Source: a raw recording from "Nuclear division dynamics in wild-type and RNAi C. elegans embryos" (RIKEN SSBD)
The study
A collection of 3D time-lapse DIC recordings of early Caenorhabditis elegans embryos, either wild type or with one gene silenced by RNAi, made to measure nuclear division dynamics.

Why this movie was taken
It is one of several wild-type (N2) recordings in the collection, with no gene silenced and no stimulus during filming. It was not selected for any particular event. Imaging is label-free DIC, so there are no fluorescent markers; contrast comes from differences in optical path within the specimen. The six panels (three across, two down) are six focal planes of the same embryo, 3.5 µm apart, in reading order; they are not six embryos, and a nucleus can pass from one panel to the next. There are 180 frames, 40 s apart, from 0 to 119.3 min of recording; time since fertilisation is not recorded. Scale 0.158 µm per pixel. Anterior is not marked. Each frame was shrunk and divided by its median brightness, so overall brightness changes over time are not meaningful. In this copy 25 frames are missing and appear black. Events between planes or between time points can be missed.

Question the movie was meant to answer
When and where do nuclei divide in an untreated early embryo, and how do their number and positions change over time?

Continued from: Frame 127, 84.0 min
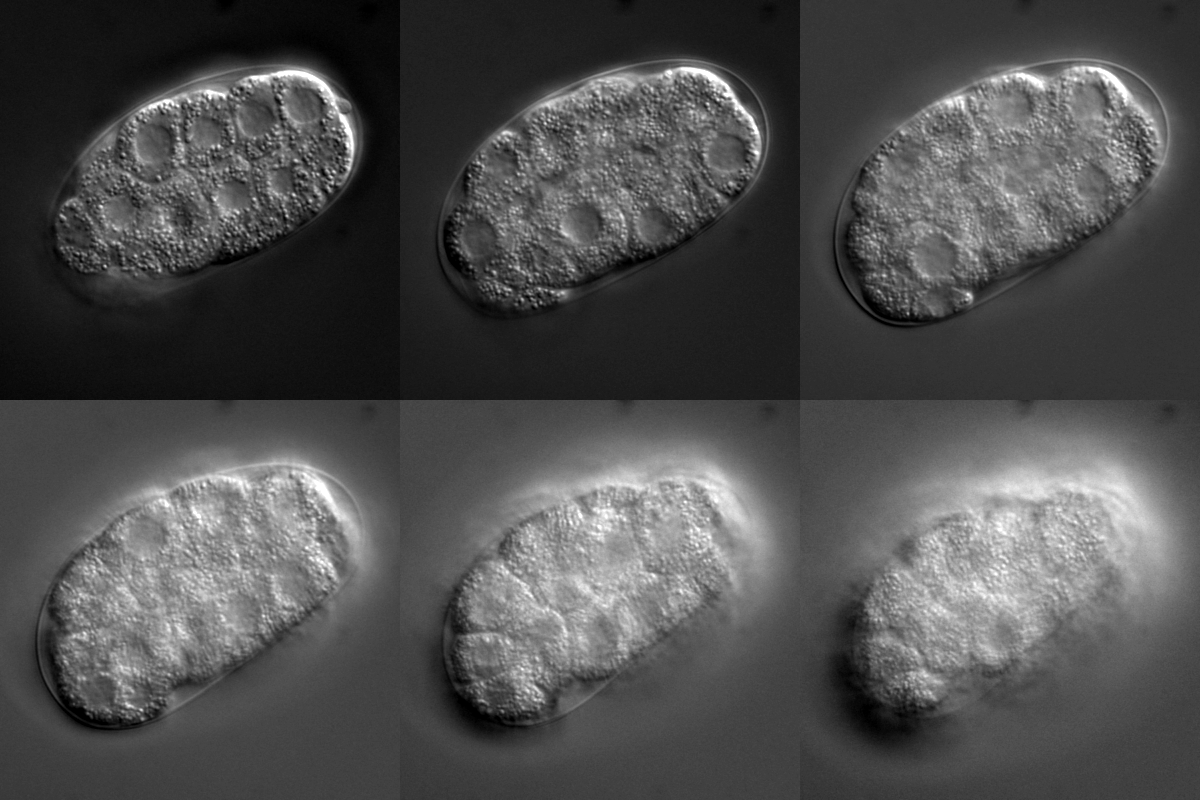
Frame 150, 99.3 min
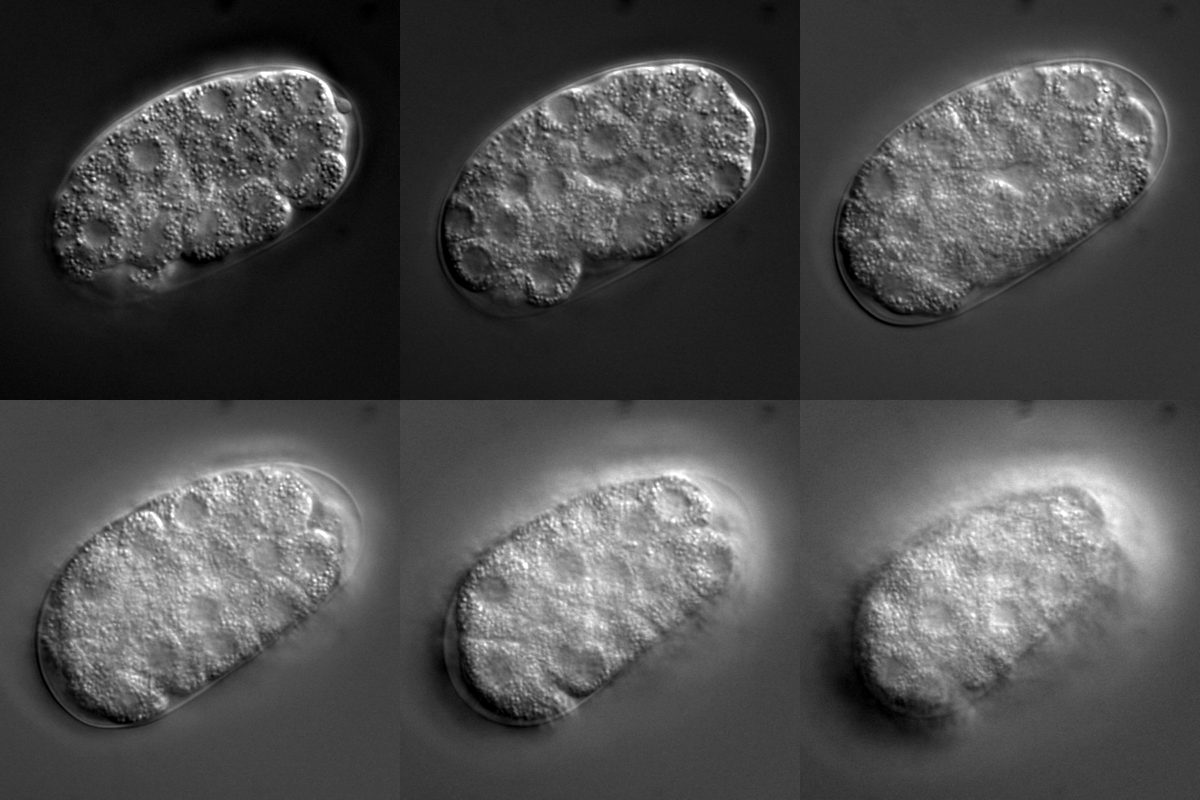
The AB lineage has completed another division wave, probably from 16 toward 32 cells, and the slow E daughters have divided inside the embryo. Most large AB nuclei in the first plane are still intact at 84.0 min. They fade by 86.0 min, new boundaries occupy the dorsal row by 86.6-88.0 min, and smaller nuclei have re-formed by 89.3 min. This is about 24 min after the previous AB round, up from about 17 min; in other work it is the intermitotic phase that lengthens (PMC4309120).

Ea's large nucleus is crisp at 90.0 min and lost by 92.0-92.7 min, and smaller nuclei re-form on either side by 94.6 min. Ep follows: its zone stretches at 93.3-94.6 min and a boundary crosses it by 96.7 min. The E daughters thus divide about 39 min after their birth and 19 min after the MS daughters, close to the long cycle attributed to high WEE-1.1 in E (PMC4152275). A bright boundary meanwhile opens near the embryo's centre, where these rounded cells part from their neighbours.

Two larger ventral nuclei, probably in MS granddaughters, turn pale by 96.6 min, and at 99.3 min rounded lobes flank deep clefts, suggesting MS-lineage cytokinesis about 24-25 min after the last MS round. A rounded posterior-ventral cell with an intact nucleus stands apart; traced from 65 min, it is probably P4.

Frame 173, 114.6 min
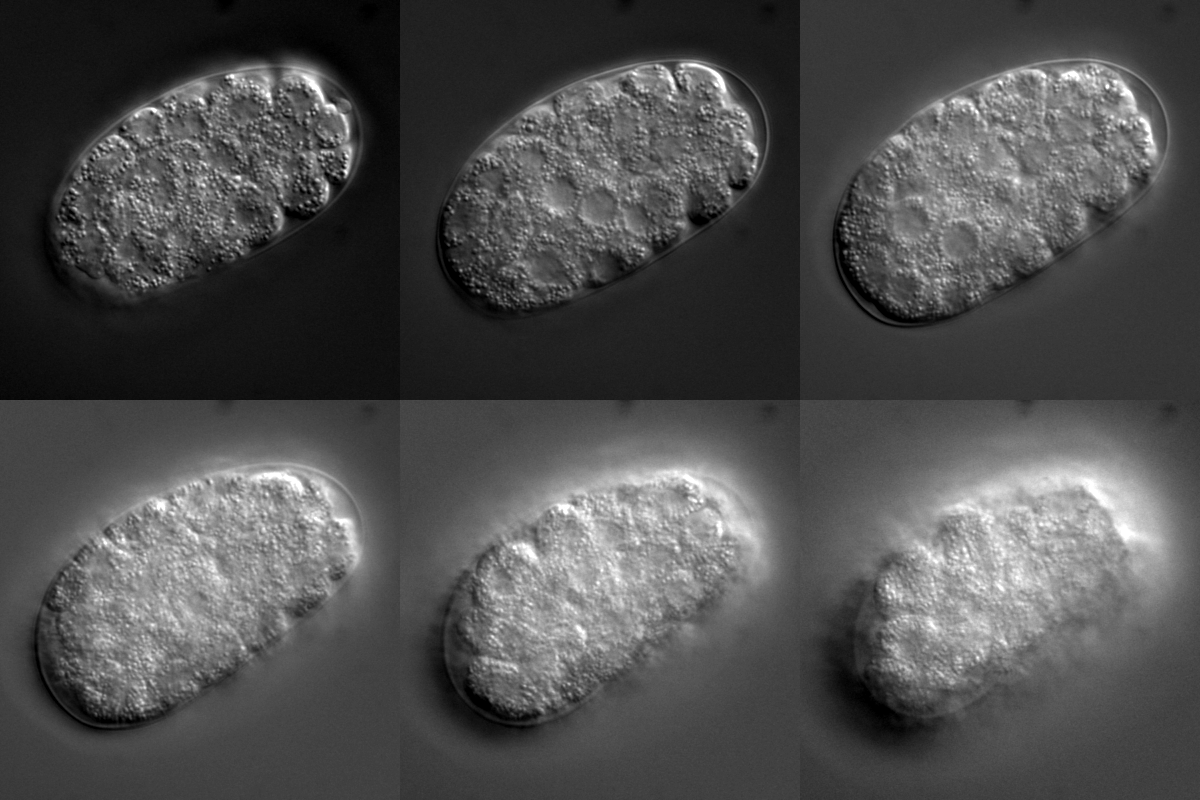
The AB lineage has probably begun its next division wave, from 32 toward 64 cells, after an interphase spent rebuilding nuclei and repacking. Large round nuclei persist in the outer cells until about 109 min. By 112.0 min the deep planes lose most of theirs, and at 114.6 min rounded dorsal lobes and a small anterior nucleus appear there, while small clear zones line the shallow dorsal edge. Clefts also open around the anterior cells, consistent with mitotic rounding and cytokinesis. The gap since the previous AB wave is about 26 min, continuing the gradual slowing.

Several large nuclei farther inside and ventrally stay crisp in the second and third planes, so those cells are out of phase; they are probably MS or E descendants, but cannot be assigned securely.

The ventral clefts seen at 99.3 min close as MS-lineage cells presumably relax and spread. Beside the rounded posterior-ventral cell, probably P4, new rounded cells separate by clefts at 100.0-102.0 min just after the neighbouring nucleus assigned to D disappears, so D has probably divided about 35 min after its birth. These cells remain distinct through 106.6 min, then flatten into the smooth outline by 112.0 min, through adhesion or perhaps gastrulation movements.

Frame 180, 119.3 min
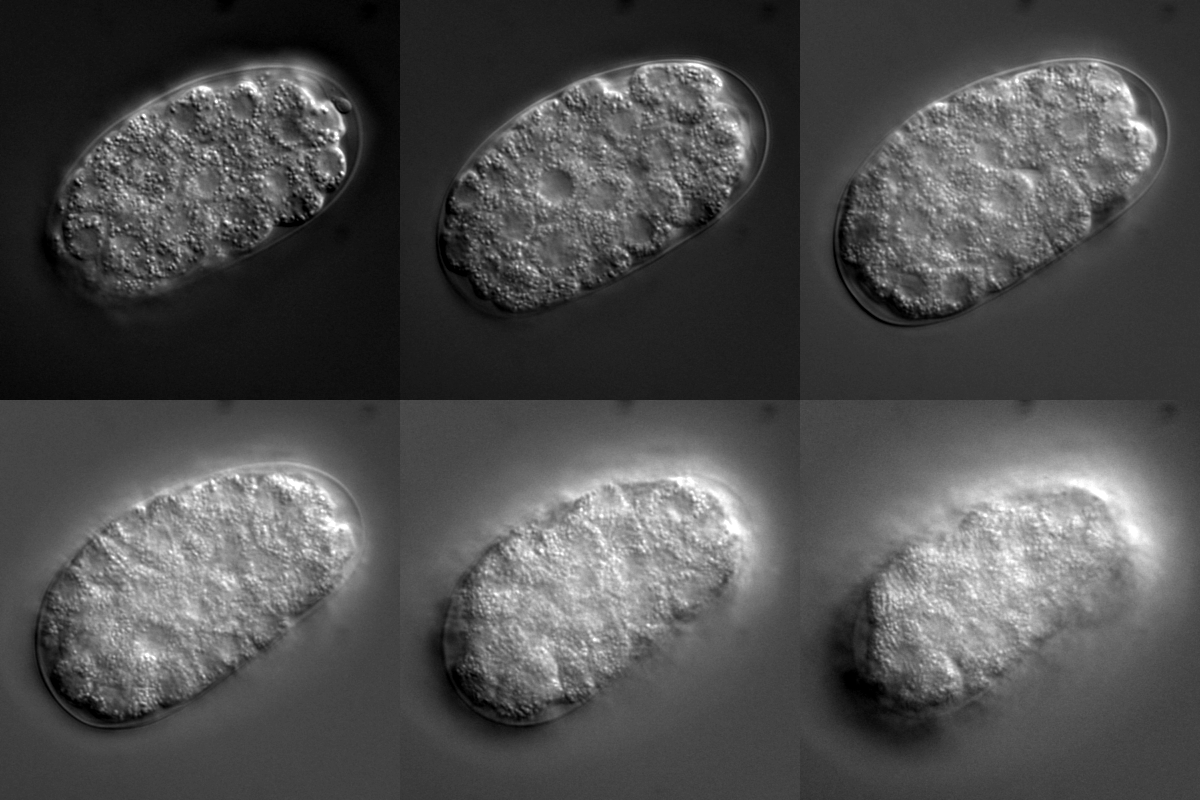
The AB lineage is completing its latest division wave. In the deep planes, the rounded dorsal lobes flatten and their clefts close by 118-119.3 min, as expected when cortical tension falls after cytokinesis and adhesion spreads contacts. In the first plane, small round nuclei re-form along the dorsal row and are more numerous by 119.3 min. An anterior-dorsal notch persists in the second plane, so AB cells are no longer tightly synchronous.

Two large posterior nuclei in the third plane remain at 116.0 min, then fade by 118.0-119.3 min as an internal boundary becomes clearer nearby. Mitosis would be early for either inner lineage: about 20 min after the last MS wave, which itself followed a 24-25 min cycle, and about 25 min after the E cells divided. Movement through depth is therefore at least as likely. One large nucleus in the second plane stays crisp, so its cell is still in interphase.

A rounded, sharply outlined posterior cell stands in the fifth plane from 115.3 to 118.0 min and has flattened by 119.3 min, and clear zones appear at the posterior-ventral end in the third. These are probably dividing cells or new daughters of uncertain identity, perhaps from C. The recording ends with gastrulation-stage cells on diverging, lineage-specific clocks, and exact counts are insecure.

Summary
The embryo divides rapidly on lineage-specific clocks, with unequal P-lineage divisions and cell contacts shaping its layout. The pronuclei already abutted at the start and lost their outlines by 3.3 min; the zygote's furrow was closing at 5.3 min and had made AB and P1 by 6.0 min. AB furrowed at 18.0 min and P1 at 20.0 min, giving four cells. The AB daughters divided together near 31 min on skewed spindles, followed by EMS (35.3-36.0 min) and P2 (38.7 min), making eight cells by 40.0 min. AB waves recurred near 46, 63, 87 and 112-115 min. MS divided near 53 min, E slightly later, C probably around 59-61 min and P3 near 64-65 min; MS daughters followed near 74 min, a C daughter near 83 min and the two E daughters near 92-96 min. Between divisions, nuclei re-formed and enlarged while rounded cells flattened together. By about 82-84 min the E nuclei lay deeper and a posterior cell, probably P4, had slid beneath them, suggestive of gastrulation. PAR polarity, cortical dynein pulling and actomyosin are known drivers of these events in other work; DIC shows only their outcomes.

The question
Partly answered: clear to eight cells, reasonable to about 24, and tentative thereafter. Nuclei rose from two pronuclei to one per cell at two cells (9.3 min), four (26.0 min), seven (36.7 min) and eight (40.0 min), then about 12 (52.0 min), 14 (58.0 min) and roughly 24 (68.6 min). Division order was AB, P1; AB daughters, EMS, P2; AB granddaughters, MS, E, C; then the next AB round and P3. Nuclei typically re-formed near the new boundary and then moved inward, although EMS's shifted ventrally. AB descendants came to occupy much of the anterior and dorsal surface. At 119.3 min nuclei are smaller and more numerous, but missing frames, plane spacing and poor deep contrast prevent an exact count.

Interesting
1. AB division intervals lengthened from about 13 min to 15, 17, 24 and 26 min. Two other wild-type recordings show the same slowing, ending near 26-27 min, so the trend is secure; single values carry about 1 min of error because frames are missing. Dilution of maternal activators or growing checkpoint delay could cause it. Nuclear tracking with histone-GFP and a PCNA reporter, plus chk-1 or plk-1 perturbation, would separate S-phase from mitotic-entry effects.

2. The Ea and Ep cells waited about 39 min to divide, against about 20 min for their MS cousins, and they sank inward during that wait. In other work, high WEE-1.1 lengthens this cycle, yet losing it does not block gastrulation (PMC4152275). Confidence is good for the delay and moderate for the inward shift of 2-3 µm. Tracking E depth and mitotic entry together in wee-1.1 mutants would show whether the delay leaves spare time for internalisation. Deep AB cells also seemed to divide up to 1-2 min before shallow ones, but a C daughter dividing nearby explains part of that.

3. AB's furrow reached the deeper planes first (18.7 min) and closed across the shallow planes by 19.3 min, suggesting one-sided ring closure; confidence is moderate. Contact with P1 or anillin and septins could bias it. End-on imaging of labelled myosin and membrane, in isolated AB cells and after ani-1 or septin depletion, would distinguish these.

